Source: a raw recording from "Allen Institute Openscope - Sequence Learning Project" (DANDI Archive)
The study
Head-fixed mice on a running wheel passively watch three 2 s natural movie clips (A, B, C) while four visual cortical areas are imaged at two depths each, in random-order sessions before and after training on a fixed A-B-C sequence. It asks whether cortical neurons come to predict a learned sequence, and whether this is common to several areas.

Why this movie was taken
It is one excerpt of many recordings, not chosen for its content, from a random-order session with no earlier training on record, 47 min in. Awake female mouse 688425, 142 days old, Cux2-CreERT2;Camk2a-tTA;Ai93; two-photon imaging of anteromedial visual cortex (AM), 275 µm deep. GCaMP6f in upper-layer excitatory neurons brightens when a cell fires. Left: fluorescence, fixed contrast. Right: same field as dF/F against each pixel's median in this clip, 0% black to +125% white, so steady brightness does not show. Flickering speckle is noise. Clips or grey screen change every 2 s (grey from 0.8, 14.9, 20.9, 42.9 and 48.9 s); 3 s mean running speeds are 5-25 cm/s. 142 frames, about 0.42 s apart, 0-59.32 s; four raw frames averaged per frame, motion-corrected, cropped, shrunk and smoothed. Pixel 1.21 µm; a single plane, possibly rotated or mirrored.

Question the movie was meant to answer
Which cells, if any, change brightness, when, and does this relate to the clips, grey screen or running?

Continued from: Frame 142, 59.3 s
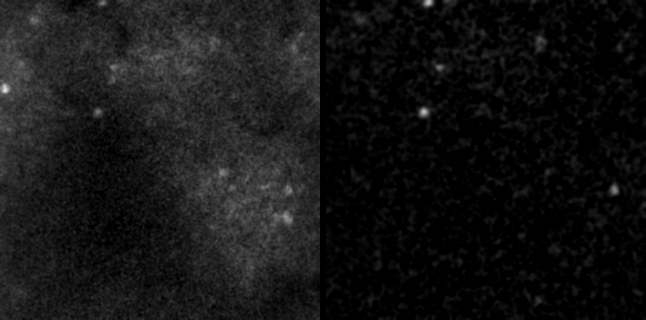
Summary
Upper-layer excitatory neurons of AM fire sparsely. Each burst admits calcium that GCaMP6f reports, and the signal fades as calcium is cleared. Typically about four sites are clearly active at any moment, and the set changes within seconds. Beneath this shifting relay, a few neurons repeat at fixed moments of a clip. A dominant neuron bursts soon after clips begin (5.5, 7.2, 9.3, 29.4, 35.3, 47.1 s), an upper-right cluster fires late in clip B, and an upper-neuropil soma fires late in clip C. Another soma fires during the first four greys but not the fifth. Activity is lowest near 20.2 s and widest at 23.1 s, when the whole field also brightens by about 6-9% for roughly one sample. Many cells return after falling near their medians, which requires new spikes, whereas slow fading may be only calcium clearance.

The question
The movie answers much of it. Some cells do follow the clips. The upper-neuropil soma fires 1.0-1.6 s into C in seven of eight complete presentations and at that lag in none of 21 others. A corner cell fires 1.0-1.8 s into B in nine of eleven, and at 1.4 s in only one of 18 others. The dominant neuron rises within 0.5 s of all five As, weakly once, and after some Bs and one C. A soma near the upper-left corner brightens in all five greys, and the small soma of the brighter neuropil in four. Shuffling the clip labels makes each preference unlikely by chance (p below 0.01, each tested singly). In another recording of the same field a week later, after three training sessions, the matched A, B, C and grey cells keep their preferences, more weakly for C. Most other cells fit no clip. In other work, V1 neurons also answer natural movies in sparse, precisely timed episodes that persist across weeks (PMC8397750). Running is only partly answered: more sites tend to be active in slower 3 s bins (r about -0.5 over 20 bins), which agrees with AM in other work (PMC8967903), but one minute cannot establish it. The untrained, random-order session cannot test prediction.

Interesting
1. Neighbouring somata in the upper-right cluster, about 15-25 µm apart, share a preference for late B but differ in strength from one B to the next (correlations 0.35-0.5). Common input is likely, although neuropil contamination may contribute. Test signal and noise correlations against distance over the full session, after neuropil subtraction.

2. The small grey-active soma may need grey and running together. It fired in four greys with running near 18-25 cm/s and was silent in the fifth, near 6 cm/s. A week later it fired in four greys at 17-21 cm/s and not in two at 8-9 cm/s. The pattern was noticed afterwards and speed is coarse, so confidence is moderate. Test all greys in the session against the full wheel trace; pupil size would separate arousal.

3. A body about 30 µm across, twice the width of ordinary somata, lights up with the same thin processes at 1.7-2.5 s and 45.0 s, and weakly at 22.7-23.1 s. A neuron just outside the plane, with dendrites in it, is likely. At these times the small grey-active soma nearby is also firing. Fast volumetric imaging of sparsely labelled neurons would show whether the two are connected or share input.

